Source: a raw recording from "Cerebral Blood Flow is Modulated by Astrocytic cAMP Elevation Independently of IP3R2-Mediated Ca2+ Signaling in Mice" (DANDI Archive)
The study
The authors ask whether raising cAMP in mouse cortical astrocytes changes blood vessel diameter, and whether this needs calcium release through IP3 receptor type 2. bPAC, a bacterial enzyme that makes cAMP under blue light, is expressed in astrocytes by AAV. Comparisons include control and IP3R2-knockout mice, startle and whisker stimulation.

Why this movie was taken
It is one of many recordings of astrocyte cAMP around a light pulse, not chosen for what it shows. Female C57BL/6j bPAC mouse, 11 weeks, ketamine-xylazine anaesthesia; somatosensory cortex from above, one-photon macroscope, 560 nm excitation. Left: Pink Flamindo fluorescence in astrocytes (brighter when cAMP rises); vessels are dark, single cells unresolved. Right: smoothed change from the first 18 s (mid-grey none, white brighter, black dimmer; ±29.8%). Blue light at 18.9 to 19.9 s; an even flash then is light leak. Clip 0 to 119.2 s, 150 frames, 0.8 s apart, each averaging 4 raw frames taken at 5 Hz. Excerpt of raw frames 231-830 of 1600, downsized; scale not recorded. Motion and bleaching are uncorrected; blood volume, movement and bleaching also alter brightness. The picture may be rotated or mirrored.

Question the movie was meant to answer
Does the cAMP indicator signal change after a 1 s blue-light pulse in a bPAC mouse, and if so when, where and in which direction?

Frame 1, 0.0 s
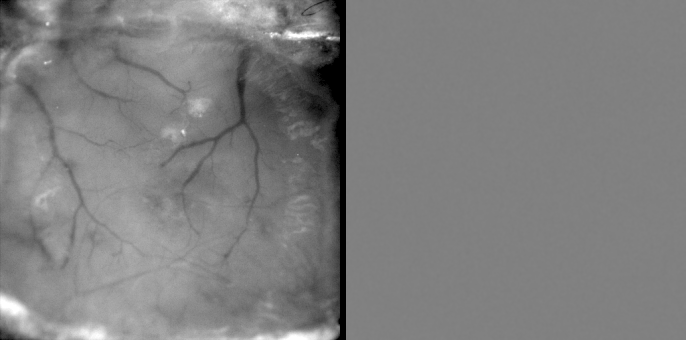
Cortical astrocytes are resting here, before any blue light, with their cAMP near its baseline. These cells tile the somatosensory cortex and wrap its vessels with endfeet, so they can sense neuromodulators and may influence vessel tone. In astrocytes generally, noradrenaline acting through Gs-coupled receptors drives adenylyl cyclase to make cAMP, and phosphodiesterases break it down. Xylazine, an alpha-2 agonist, probably keeps noradrenaline release low in this mouse. bPAC bypasses the receptors: blue light switches on its cyclase, which makes cAMP from ATP and stays active for some seconds after the light ends. The pulse therefore tests whether astrocytes alone can raise cAMP, and how long clearance takes.

Pink Flamindo gives the parenchyma a diffuse glow, the pooled signal of many astrocytes and their fine processes. Branching surface vessels cross it as dark trees because haemoglobin absorbs the light, so a change in blood volume could mimic or mask a change in cAMP. The few bright patches may be uneven expression or overlying tissue.

The change map is flat across parenchyma and vessels alike, so no region departs from its own pre-light average. That average includes this moment, so flatness shows stability, not the absolute cAMP level.

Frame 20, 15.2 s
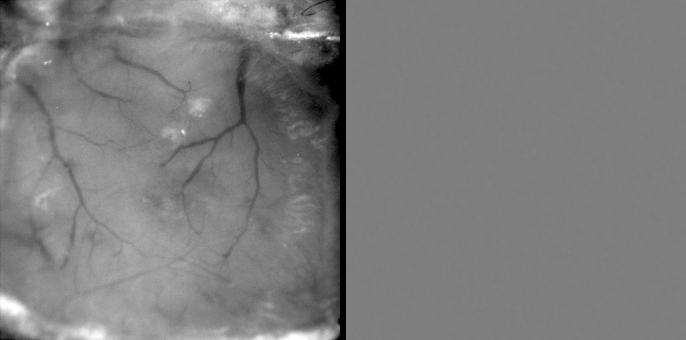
The astrocytes hold a steady cAMP level through these 15 s, with synthesis and phosphodiesterase breakdown presumably in balance. Pink Flamindo shows no wave or local patch on the change map, and its field average stays within about 0.3% of the pre-light mean, so spontaneous noradrenergic drive does not shift the pooled signal noticeably. Small or opposing changes in single cells would be averaged out here.

There is only a very slight downward drift, near 0.2% per 10 s, which slow bleaching could give. The stability also suggests that the 560 nm imaging light is not progressively driving bPAC, whose flavin absorbs mainly blue. A constant low cyclase activity, from imaging light or in the dark, would already be part of the baseline and stay hidden.

The surface vessels keep their course and width, and no vessel-shaped pattern appears on the map, so blood volume and brain position look steady too. Any sizeable departure after the pulse will stand out against a quiet baseline, but a small late loss could be drift alone.

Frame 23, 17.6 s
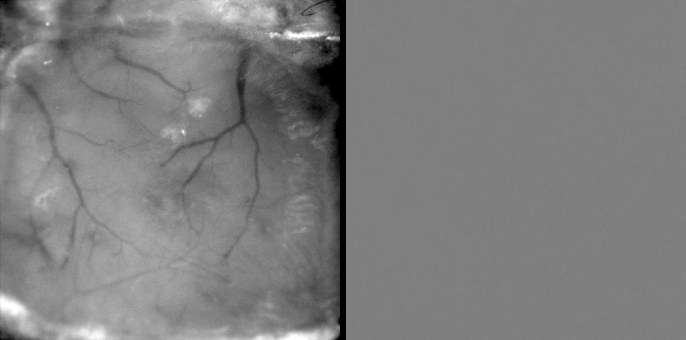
The astrocytes are still at their resting cAMP level about a second before the blue pulse. Pink Flamindo stays flat on the change map over parenchyma and vessels alike, and the surface vessels keep their course and apparent width, so neither the indicator nor blood volume has visibly shifted.

This last stretch matters mainly for timing. No rise or fall is already under way, so a change that begins with or after the light could not be the continuation of an earlier trend. A spontaneous event that happened to coincide with the pulse would still be possible, though the quiet of the whole baseline makes that less likely. In the astrocytes, bPAC is presumably sitting in its low-activity dark state, with ATP available and phosphodiesterases matching whatever little cAMP is made.

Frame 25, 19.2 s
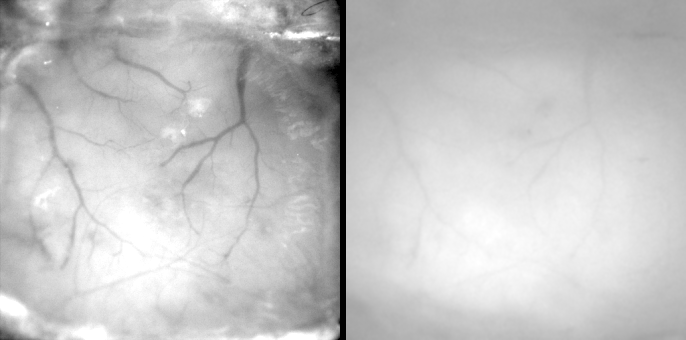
The blue pulse is now reaching the cortex, so bPAC in the astrocytes is entering its active state: its flavin absorbs the light and the attached cyclase turns ATP into cAMP. In neurons, currents opened by bPAC's cAMP peak within 1.2 s of a 50 ms flash (PMC8522238), so a rise inside this frame is plausible.

The brightening probably mixes leaked light with a real Pink Flamindo rise. It covers nearly the whole field, including tissue at the margins, with a broad maximum resembling a lamp's spread, as leak should. Yet the central cortex gains about 22%, against about 10% in a control mouse given the same pulse, so leak of that size would leave roughly half unexplained. The exact onset of the cAMP rise stays hidden, and a brief photoactivation of the mApple-based indicator could add to it.

The surface vessels show faintly on the map because they brighten less than the parenchyma, probably as haemoglobin absorbs the light; the same appears in the control, so this is not evidence of dilation or constriction.

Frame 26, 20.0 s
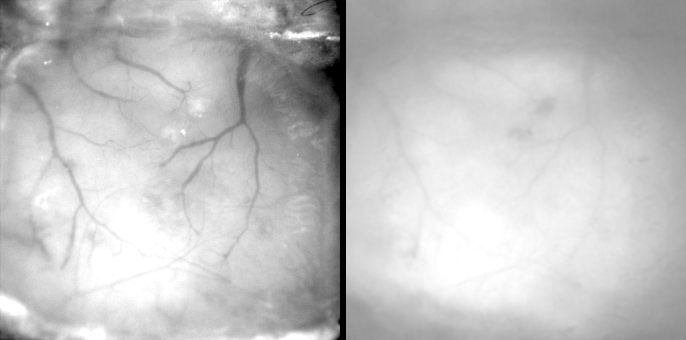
The astrocytes have now raised their cAMP, because the brightening behaves as an indicator response rather than leaked light. The pulse ends at about 19.9 s, yet the parenchyma averages about 22% above baseline and is brighter still in one broad area between the vessel trees, while the margins and one lateral flank have dimmed since 19.2 s. Fading leak alone should weaken everywhere; in a control mouse given the same pulse only about 2% remains at this moment. Most of the signal is therefore Pink Flamindo in expressing cortex, reached in about a second.

The bright parenchymal patches now stand out as brightening less than their surroundings, which suggests they hold little responsive indicator or more constant background. The vessels also lag, as expected where blood masks the astrocytes, and keep their apparent width.

bPAC's cyclase stays active for seconds after light, so synthesis probably still outpaces phosphodiesterases. The strongest area could reflect more indicator expression, more bPAC or more blue light.

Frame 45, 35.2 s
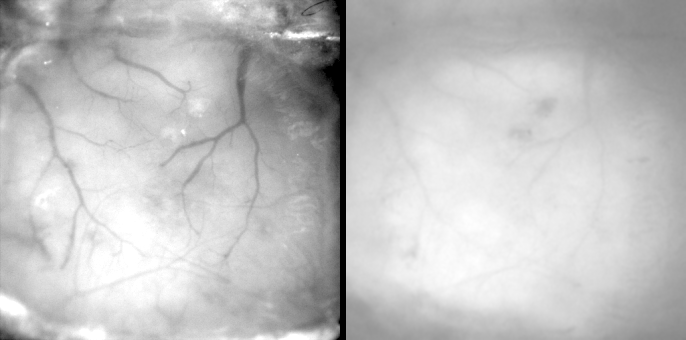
The astrocytes are holding raised cAMP 15 s after the blue pulse. Pink Flamindo stays on a plateau of about 23% over the central cortex from about 21 to 28 s and has eased only to about 21% by now. The strongest area exceeds the map's range until about 29 s, so its true peak cannot be read. The flank nearest the quieter window edge loses about a tenth of its rise, the strongest area less in proportion. The margins are raised too, from about 3% to over 10%, probably partly by scattered fluorescence.

The rise was thus fast and the fall slow. bPAC probably makes a burst of cAMP and then shuts off over some seconds, leaving phosphodiesterases a large pool. Indicator saturation is likely to help flatten the top: a 200 ms pulse in this mouse also reached about 17%. No wavefront spreads.

A control mouse given the same 1 s pulse is back at baseline within a second of its end, so neither leak nor blue light alone readily gives this persistence. Pink Flamindo without bPAC also responds little to blue light in cultured cells (PMC5544736). The main surface vessels keep their width.

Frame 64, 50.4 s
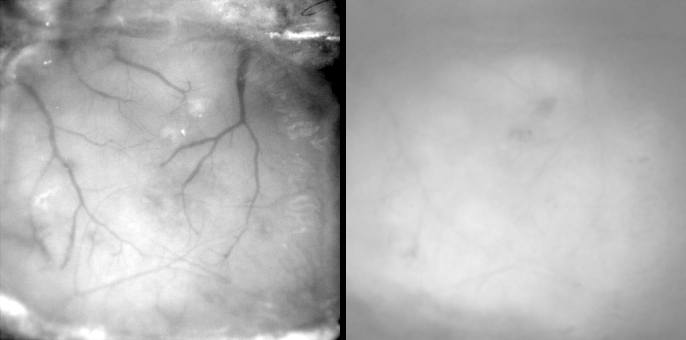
The astrocytes are probably clearing cAMP now, though the pool is far from emptied: 30 s after the pulse, Pink Flamindo is still about 17% above baseline across the central cortex. It falls smoothly from 35.2 s with no step or second rise, as expected if bPAC has shut off and phosphodiesterases, perhaps with some cAMP export, dominate. The fall is quickening, which fits an indicator coming off saturation as the pool drains.

The fall is uneven. The parenchyma along one flank and near the adjoining window edge loses a third to nearly half of its remaining rise, while the central cortex and opposite side lose only about 15 to 20%, making the response patchier. Astrocytes on the fast side may have made less cAMP: light leak in a control mouse was weaker on the matching side of the field, so the blue dose may have been lower there too. The margins dim as well, probably as scattered fluorescence weakens.

Vessels fade on the map as the surrounding signal falls, and the large ones keep their width. The same control dims by only about 0.5% by this time, so bleaching or blood volume is unlikely to explain much of the drop.

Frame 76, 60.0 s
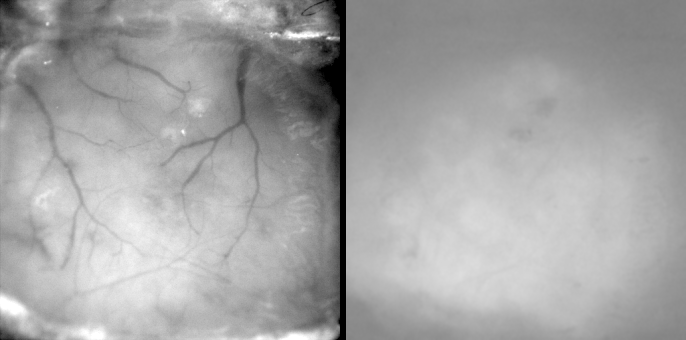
The astrocytes keep clearing cAMP, and by 40 s after the pulse those along the upper part of one flank and near the adjoining window edge are approaching their pre-light level. Pink Flamindo falls smoothly across the field, with no rebound or second rise, so phosphodiesterases probably now outpace any residual bPAC activity. The central cortex toward the opposite window edge also dims but stays clearly raised, and a weaker island persists around the bright patches.

The raised area therefore shrinks toward the centre and the opposite flank. The size of the early rise does not set this order: the slow flank rose less than the fast one (about 18 against 20%) yet keeps about 65% of its rise against 37%. A saturated indicator would hide a larger pool on the slow side, where leak in a control mouse suggests more blue light. In this same mouse a 200 ms pulse falls to half some 20 s sooner than a 1 s pulse, which also ties duration to dose. Regional phosphodiesterase activity remains possible.

The surface vessels nearly vanish from the map, with no dark borders and no width change, which argues against marked dilation of the large ones.

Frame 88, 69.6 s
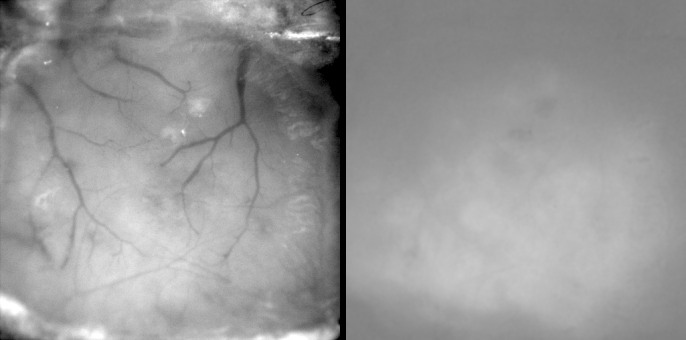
The astrocytes are still clearing cAMP 50 s after the pulse, and the pool is now shrinking in the strongly responding cortex too. Pink Flamindo falls steadily across the parenchyma, with no step or rebound. The strongest area drops from about 19 to 13.5% in these 10 s, several times faster than just after the plateau, so indicator saturation is probably not holding it up any longer, though it likely did so earlier.

The loss does not scale with the signal that remains. The flank and window edge that cleared early lose more than half of theirs, the central cortex about a quarter, and the opposite flank a fifth. One phosphodiesterase rate with a linear indicator would give equal fractions everywhere, so either the indicator still compresses the larger pools, breakdown is itself near saturation, or clearance differs between regions. The island around the bright patches has almost merged with the low flank.

The bright patches stand out less on the map as surrounding astrocytes lose signal. Large vessels keep their width and no vessel-shaped dimming appears, so clearance remains the simplest explanation; a control mouse drifts down by only about 1% by this time.

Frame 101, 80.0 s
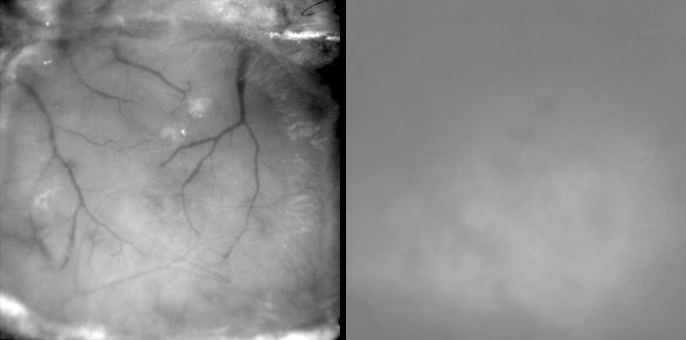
The astrocytes are in the late stage of cAMP clearance: a minute after the pulse, those along the low flank have returned close to their pre-light level, while the central cortex still holds an excess of 7 to 10%. Pink Flamindo keeps falling smoothly, and the weak island around the bright patches has nearly gone. Currents opened by bPAC's cAMP in neurons fall by half in about 10 s after a 50 ms flash (PMC8522238), so little synthesis probably remains here and phosphodiesterases set this slow tail.

The flank settles near baseline, which limits how much bleaching or a lasting rise in capillary blood volume can contribute. The limit is not zero: a control mouse has drifted down by about 1.4% at this time, so a flank at zero may still hold a similar small cAMP excess.

The remaining signal is mottled, and its brighter patches stay in place as they fade. That fits fixed local differences in bPAC or indicator expression, or in light reaching the tissue, rather than cAMP spreading between astrocytes.

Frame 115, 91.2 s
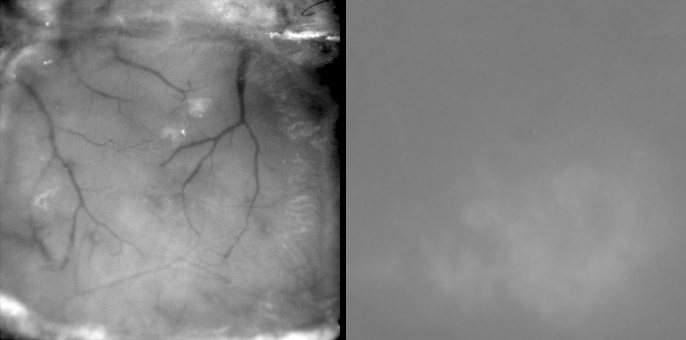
The astrocytes are finishing clearance: 71 s after the pulse, only the central cortex and a few patches beside it still show a clear cAMP excess, now about 2 to 7%. Pink Flamindo has halved or more there since 80 s, with no step or rebound. The low flank, already near baseline, slips about 1% further and now lies slightly below its pre-light level. A control mouse given the same pulse is about 1.6% down at this time, so slow drift, probably bleaching, is enough to explain the slip; it is small beside the fall from the 23% plateau.

The weaker signal between patches fades into the background, so the raised area looks smaller and more broken up. One rounded patch keeps its position and outline as it dims, which again favours fixed differences in expression or light dose over cAMP moving between astrocytes. Phosphodiesterases probably still slightly outpace synthesis, although slow indicator unbinding or a trace of active bPAC could lengthen this tail.

The large vessels keep their apparent width, so the residual signal does not track any visible vascular change.

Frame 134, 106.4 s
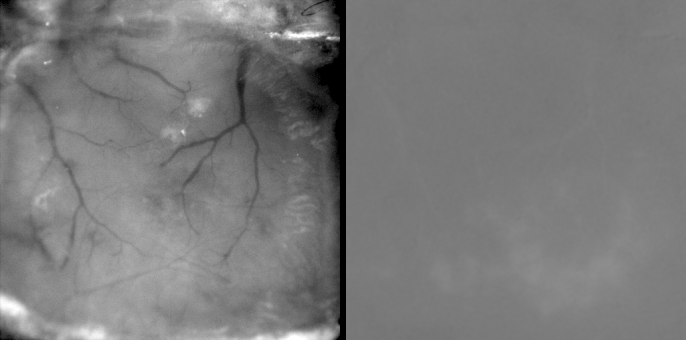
The astrocytes have cleared most of the remaining cAMP: 86 s after the pulse, Pink Flamindo stays raised, by up to about 3%, only in a faint, broken arc around the central cortex and a few patches beside it. The tissue inside the arc fades to near its surroundings, while the arc dims in place, so this looks like unequal pools emptying rather than cAMP spreading outward.

The low flank slips further, to about 1.5% below its pre-light level. A control mouse given the same pulse sits about 1.8% down at this time, and this mouse after a 200 ms pulse about 2% down, so slow drift such as bleaching accounts for the dip without any cAMP below rest. Measured against that drift, the arc's excess is a little larger than it looks.

From about 96 to 101 s, parts of the large vessels appear on the map as faint lines brighter than the parenchyma, the reverse of the pulse. The same lines appear in the control mouse, so they need no cAMP response: vessels probably lose less because they carry less astrocyte signal. Slight constriction remains possible, but vessel width is steady to within about 2%.

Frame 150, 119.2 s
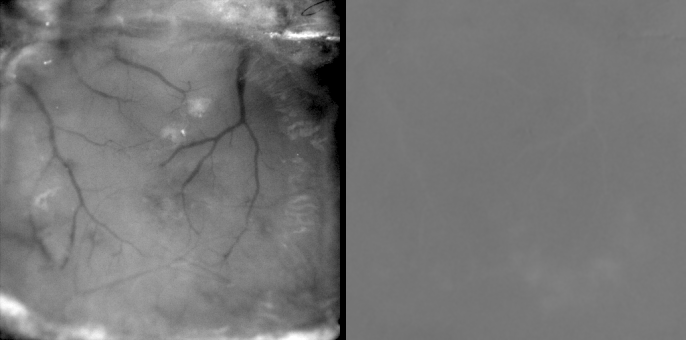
The astrocytes have nearly finished clearing the light-evoked cAMP: 99 s after the pulse, Pink Flamindo is only about 1 to 2% brighter than its surroundings in a few patches along the far part of the arc, and hardly any tissue remains above its own pre-light level. The arc's sides fade in place, without moving outward, so phosphodiesterases are probably emptying the last local pools.

Most of the parenchyma, including the tissue inside the arc, now lies about 2% below its pre-light level. A control mouse drifts down by the same amount, as does this mouse after a shorter pulse whose response has long ended, so slow drift, probably bleaching, explains the dip and cAMP below rest is not needed. Allowing for it, most of the cortex is back at its resting level.

More of the large vessels now show as faint bright lines, as in the control mouse; their width is steady to within about 2%.

Overall, the signal rose within about a second across most of the cortex, held for some 8 s, then decayed over more than a minute. The control mouse lacks any lasting rise, so this fits bPAC-driven cAMP.

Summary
Blue light activates bPAC in astrocytes, which makes cAMP without needing receptors; phosphodiesterases then break it down. Pink Flamindo reports the pooled balance of the two. From 0 to 17.6 s the signal was steady apart from a very slight drift. At 19.2 s light leak brightened the whole field and masked the onset, though probably about half of the central brightening was already indicator. At 20.0 s, as the pulse ended, the central cortex stood about 22% above baseline while the margins dimmed. A plateau near 23% lasted from about 21 to 28 s; the strongest area exceeded the map's range. The signal was still about 21% at 35.2 s and 17% at 50.4 s, fell fastest around 50 to 70 s, and never rebounded. One flank was near its pre-light level by 80 s, while the central cortex kept 7 to 10%. By 106.4 s a broken arc remained, and by 119.2 s only faint patches, with most of the cortex about 2% below baseline, as in a control mouse. No spreading wave appeared, and the main surface vessels kept their width to within about 2%. Fast synthesis followed by slow clearance, read through a partly saturated indicator, is the likeliest explanation.

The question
Yes: Pink Flamindo rises after the pulse, consistent with increased astrocyte cAMP. It rises across most of the parenchyma, is nearly complete by 20.0 s, and falls to half about 50 s after the pulse, lasting longest in the central cortex toward one flank and in patches beside it. The frames at 20.0, 35.2, 50.4 and 80.0 s show this best, against the flat baseline at 0 to 17.6 s. The movie clearly answers whether, where and in which direction the indicator signal changes; the timing is limited only at the onset, hidden by leak, and at the end, blurred by slow drift. A control mouse given the same pulse shows the flash alone, about 10%, and is back at baseline by 20.8 s, which supports attributing the lasting rise to bPAC. That is one mouse, and its indicator expression is not known here.

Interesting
1. How long the signal lasts is not set by how high it rises. One flank rose less than the opposite flank yet cleared much later. The slow side matches where leak in the control mouse was brighter, two other recordings of this mouse show the same map, and a 200 ms pulse fell to half some 20 s sooner. A larger cAMP pool hidden by saturation is likely, though clearance may differ regionally; moderate confidence. Test: graded light doses with a mapped beam, with and without phosphodiesterase inhibitors, and expression mapped afterwards.

2. The signal held a plateau for about 8 s and then fell ever faster before slowing, unlike a simple exponential. Indicator saturation, saturated phosphodiesterases or lingering bPAC activity could each do this. The shape is well supported, its cause uncertain. Test: repeat with a cAMP indicator of different affinity and with phosphodiesterase inhibitors.

3. The main surface vessels show no width change above about 2% during the long rise, and their late bright lines also appear in the control mouse. They may respond weakly under ketamine-xylazine, or arterioles and capillaries may change below this resolution; low confidence. Test: two-photon diameter measurements of arterioles and capillaries alongside cAMP, awake and anaesthetised.

